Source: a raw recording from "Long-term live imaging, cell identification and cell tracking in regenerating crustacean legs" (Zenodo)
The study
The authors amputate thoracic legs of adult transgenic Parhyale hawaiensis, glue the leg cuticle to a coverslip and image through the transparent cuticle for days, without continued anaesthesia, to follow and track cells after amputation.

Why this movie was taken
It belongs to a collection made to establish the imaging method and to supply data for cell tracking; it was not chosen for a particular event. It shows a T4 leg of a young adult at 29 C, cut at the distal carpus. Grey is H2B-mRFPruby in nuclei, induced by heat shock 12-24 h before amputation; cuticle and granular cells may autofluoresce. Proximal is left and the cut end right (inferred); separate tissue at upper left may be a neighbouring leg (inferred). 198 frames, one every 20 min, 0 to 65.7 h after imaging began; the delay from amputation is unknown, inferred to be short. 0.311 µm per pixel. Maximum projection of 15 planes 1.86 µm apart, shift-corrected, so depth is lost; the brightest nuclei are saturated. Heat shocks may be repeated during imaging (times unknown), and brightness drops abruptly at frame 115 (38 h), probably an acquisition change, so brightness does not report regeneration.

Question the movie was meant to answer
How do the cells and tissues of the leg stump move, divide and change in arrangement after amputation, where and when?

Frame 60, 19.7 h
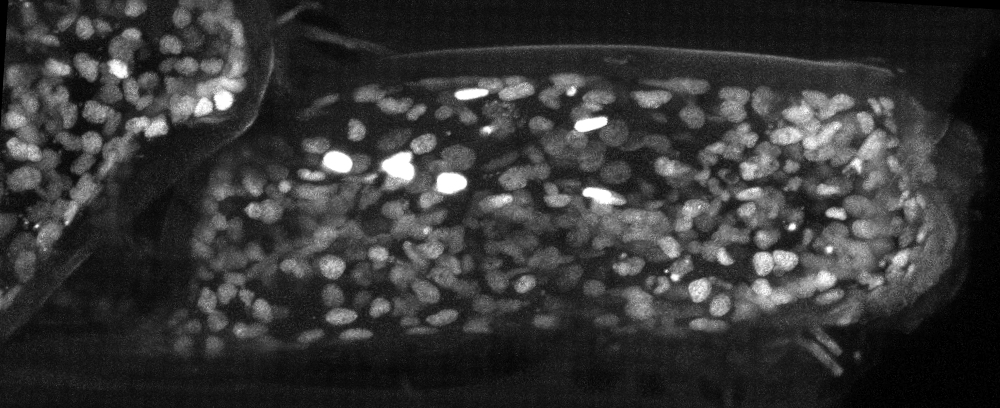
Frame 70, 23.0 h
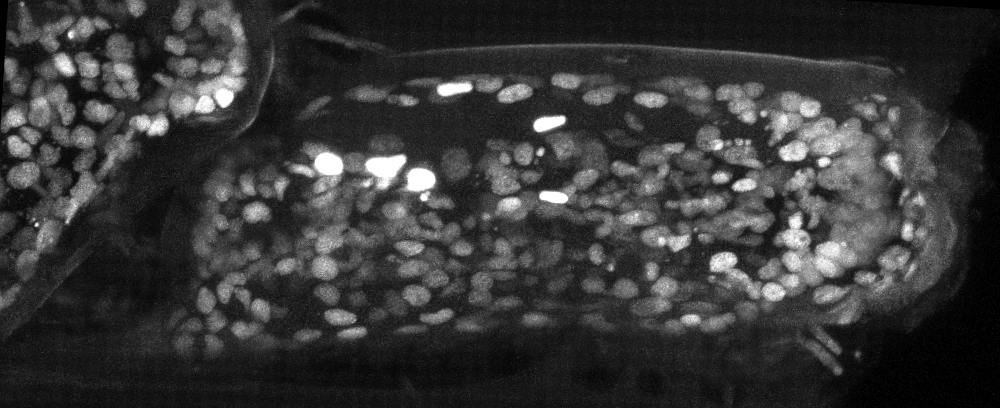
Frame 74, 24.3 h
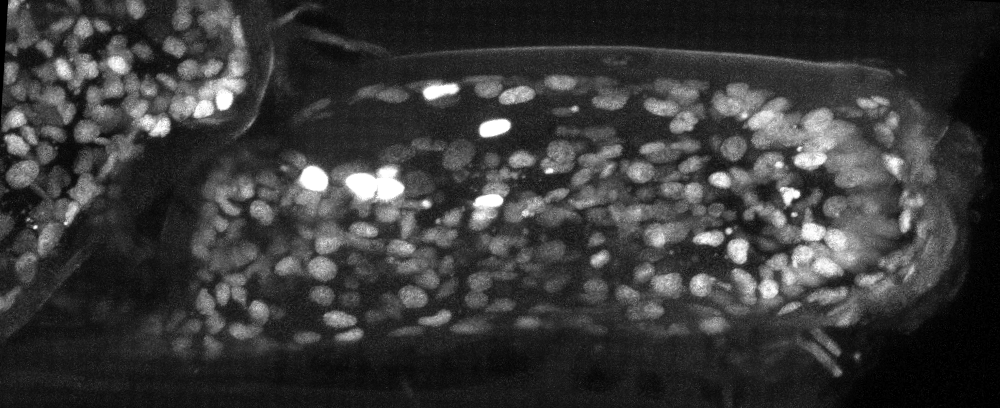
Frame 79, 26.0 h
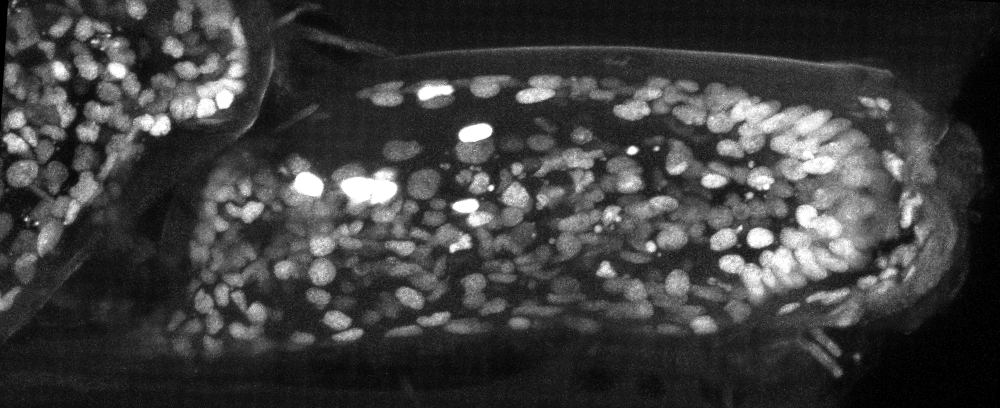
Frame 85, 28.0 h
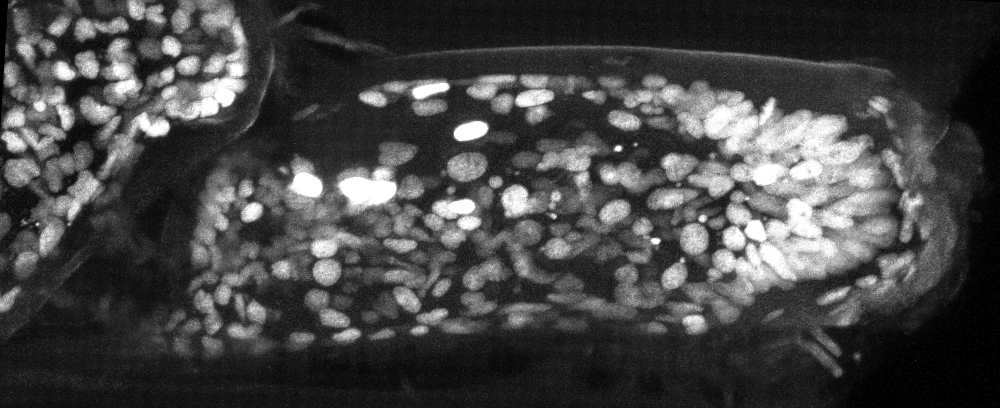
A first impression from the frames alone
Internal tissue recoils toward the body in abrupt steps nearly a day into recording. Seen: the flat nuclear pair is stable for many hours, then between 19.7 and 20.3 h one member jumps about 12 µm toward the body while the other moves about 6 µm distally. Further steps follow at 22.3-22.7, 23.3-24.3 and 25-26 h; nuclei behind follow by smaller amounts and lower-margin epidermis barely moves. Inference: a mechanically linked tissue held stored tension and lost its distal attachment in stages. The steps precede or overlap assembly of the columnar epithelium, so release of tension might help that sheet to round up and crowd. Muscle contraction alone explains the opposite motion of the pair less well.

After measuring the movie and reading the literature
A cut-leg strand shortens in sudden coordinated jerks
About 20 hours into filming one cut crustacean leg, six bright nuclei inside the stump jumped toward the body together in several abrupt steps while most matched nuclei near them stayed put, as if one strand, perhaps a muscle, were shortening.

What decides the mechanism could not be tested: there is no muscle or nerve marker, no depth and no tension measurement, and the one other movie does not repeat the event (0 of 1).

In one cut Parhyale leg, six very bright flat nuclei lie along a nucleus-poor band in the stump. They are all the saturated objects at frame 60 outside the region near the wound (6 of 10 in the stump). After frame 37 they are nearly still; then between frames 60 and 62 all six move toward the body, by 12-13 µm mid-stump and 3 µm proximally. Further steps come at frames 68-69, 71-74 and 76-79, and eight frame intervals carry essentially all of one nucleus's 37 µm net movement over frames 60-82. Smaller steps already occurred at frames 28-30 and 35-36, so this is not a single late onset.

The displacement grows with distance from the proximal carpus, as in one shortening strand. The graded pattern repeats in the first three step intervals but changes later, and one other saturated nucleus among them at frame 68 does not move. In a box around the strand, 17 of 25 matched nuclei stay still during the first interval; 36 could not be matched. Setae, scab and the neighbouring leg are still. Thus the first reader's numbers hold, but for a strand, not for the internal tissue as a whole.

Could the projection make this? It cannot create simultaneous jumps in six nuclei. It can place strand and still cells side by side when they lie at different depths, and it could make the opposed pair from two unrelated nuclei. Motion in depth and anything faster than 20 min are lost, and saturation blurs L and its partner.

That partner's outer edge moves 6 µm toward the wound in the first interval and it later rounds up, but it does not recoil with the second. It suggests a broken link, from a single pair. Reverse movement follows three steps and is absent or slight after three others, so contraction and passive recoil remain open.

I infer a muscle or tendon-like strand (0.7), with staged loss of its distal hold at 0.45. The nearest paper I opened, PMC5079749, reports that distal muscles detach and degenerate, and that nerves retract. What is left as new is the abrupt, stepwise course in this one leg. A heat shock may have contributed to later steps, and an incidental tear is possible (5 of 37 legs damaged). A role in shaping the distal sheet is unsupported: the sheet is columnar by frames 60-66.

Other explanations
1. Muscle contraction with remaining attachments intact (about 0.25). For: reverse movement after 3 steps; repeated episodes from frame 28. Against: no recovery of length; partner separates.
2. Nerve retraction (about 0.1). For: nerves are reported to retract from the tip (PMC5079749). Against: nuclei 23 µm apart across the leg move alike. No neural marker.
3. Independently migrating cells (<0.03). Against: 6 of 6 step in the same intervals, graded with distance.
4. Stage drift, registration or whole-animal movement (<0.03). Against: cuticle, scab and neighbour still; 17 of 25 matched nuclei in the strand box still.
5. Heat shock as contributor to later steps (about 0.15). For: label rises from frame 77, so a shock near 70-77 is possible. Against: the first large step precedes the rise by over 5 h; the second rise (frame 126) has no step.
6. Incidental tear from mounting: 5 of 37 legs showed tissue damage/retraction. Not excluded.
7. For the opposed partner only: two unrelated nuclei overlapping in projection, one drifting independently (about 0.35).

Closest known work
PMC5079749 (opened by passages), nearest: distal muscles in Parhyale stumps usually detach and degenerate, nerves retract, proximal tissue retracts slowly. Same: loss of distal muscle before proliferation. Left as new: abrupt multi-step course with measured, graded displacements, in one leg.
PMC12334163 (source paper, opened by passages): later podomere retraction and pulsation. Differs: not abrupt, not a single strand.
PMC4096842 (abstract only): zebrafish muscle detaches on contraction when attachment matrix is defective. Same: contraction can break attachment. Differs: mutant vertebrate, no amputation.
PMC3335404 (abstract only): isopod muscle-tendon-cuticle anchoring; background.

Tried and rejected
Dense block-matching flow: too noisy to map the territory. Border analysis for registration shifts: uninformative. Thresholded scab-gap area: did not follow the gap seen by eye. Tracks of L and P3 after frame 71 jump to other nuclei; not used. Backward match of the partner failed (0.49), and template tracking of one dim neighbour of U (dimA) jumped erratically by 17 px; the stationary-neighbour claim now rests on the 17 of 25 matched patches. Withdrawn from the first version: constant ratios as a general property, and rebound after most steps.

